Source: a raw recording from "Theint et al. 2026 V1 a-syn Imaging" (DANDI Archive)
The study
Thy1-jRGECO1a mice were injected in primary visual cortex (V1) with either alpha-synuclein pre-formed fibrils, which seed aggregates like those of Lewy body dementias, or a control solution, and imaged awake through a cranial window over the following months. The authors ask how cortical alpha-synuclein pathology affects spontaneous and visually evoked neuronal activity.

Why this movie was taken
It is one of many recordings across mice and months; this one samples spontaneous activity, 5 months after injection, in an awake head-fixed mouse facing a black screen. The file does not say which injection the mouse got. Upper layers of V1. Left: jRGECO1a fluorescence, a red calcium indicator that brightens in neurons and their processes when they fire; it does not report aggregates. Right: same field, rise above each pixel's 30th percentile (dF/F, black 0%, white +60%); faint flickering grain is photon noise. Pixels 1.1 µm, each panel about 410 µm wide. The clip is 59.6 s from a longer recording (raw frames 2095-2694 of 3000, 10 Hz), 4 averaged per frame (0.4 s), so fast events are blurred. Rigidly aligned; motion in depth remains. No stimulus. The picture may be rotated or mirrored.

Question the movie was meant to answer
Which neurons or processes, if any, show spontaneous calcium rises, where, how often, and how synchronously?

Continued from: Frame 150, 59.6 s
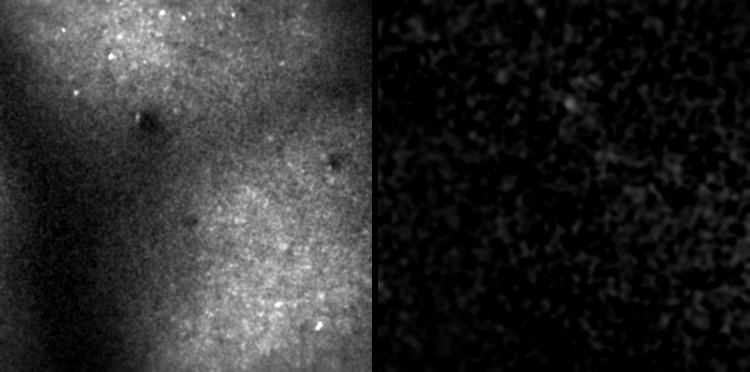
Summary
Excitatory neurons in upper V1 carry jRGECO1a, which brightens when firing lets calcium in and fades within a fraction of a second. The resting image is mainly neuropil, the mesh of dendrites and axons, but the active sites are mostly 9-11 µm wide, and several are rings with dark centres. That fits small somata, whose nuclei exclude the indicator, blending into the neuropil until they fire; some may be thick dendrites. The plane is probably upper layer 2 or its border with layer 1.

Activity is sparse, local and recurrent. One lower site fires at 1.6, 15.2, 17.6-18.4, 42.8-43.2, 49.2-50.8 and 54.0 s. Another gives the 10.0 and 13.2 s events, an upper edge site peaks at 8.4 s and recurs near 26, 30 and 34 s, and a third upper site fires at 15.2, 20.4 and 49.2 s. An isolated lower transient occurs at 39.2-39.6 s. Rises outlasting about half a second imply continued firing.

The neuropil fluctuates by several percent over the whole field, as at 3.2, 12.4, 17.6, 20.4 and 43.2 s. The cortex does move in depth, clearly at 0.4-0.8, 11.6-12.8, 18.0, 40.8-41.6 and 49.6 s, but most diffuse swings do not track these changes in anatomy. Shared input is a good candidate, not proven.

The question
Yes: neurons, probably including cell bodies, show spontaneous calcium rises. By one threshold, about 28% dF/F above the local surround, roughly 38 rises occur at about 22 sites in 60 s, 16 in the upper territory and 22 in the lower, so neither is silent. A few sites supply many of the rises, and weaker ones bring the number of sites to several dozen. Most fire singly or in small groups. The exception is 43.2-44.0 s, when about nine sites in both territories are raised at once, modestly more than independent firing predicts; no field-wide event with most sites active appears. Depth movement makes some rises uncertain, particularly parts of the most active lower site's record. No effect of alpha-synuclein can be judged, because the injection is unknown.

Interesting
1. A few sites dominate. The most active lower site tends to be bright when the anatomy is displaced, yet it stays bright at 43.2 and 50.8 s at normal depth. Movement may refocus it, or the animal may move when the cell fires. Confidence that it fires repeatedly is moderate to high. A calcium-independent structural label in another colour, fast volumetric imaging and a behaviour camera would separate these.

2. At 43.2-44.0 s, scattered somata and an oblique string of lower spots rise just after the neuropil does, as if a brief shared input recruited them. Confidence is low to moderate, because it is one event. The full recording with pupil or locomotion tracking would test whether such moments recur with arousal.

3. Rings about 10 µm across come and go in the lower territory (12.4 s), at the upper territory's far edge (20.0, 36.4, 42.0-44.0 s) and beside a steady upper punctum (55.2, 57.2 s). They are probably small somata that become visible when calcium rises; the steady punctum may be lysosomal indicator. Confidence is moderate. A z-stack with a nuclear label, then matched histology for neuronal and phosphorylated alpha-synuclein markers, would confirm the cells and show whether active ones bear pathology.

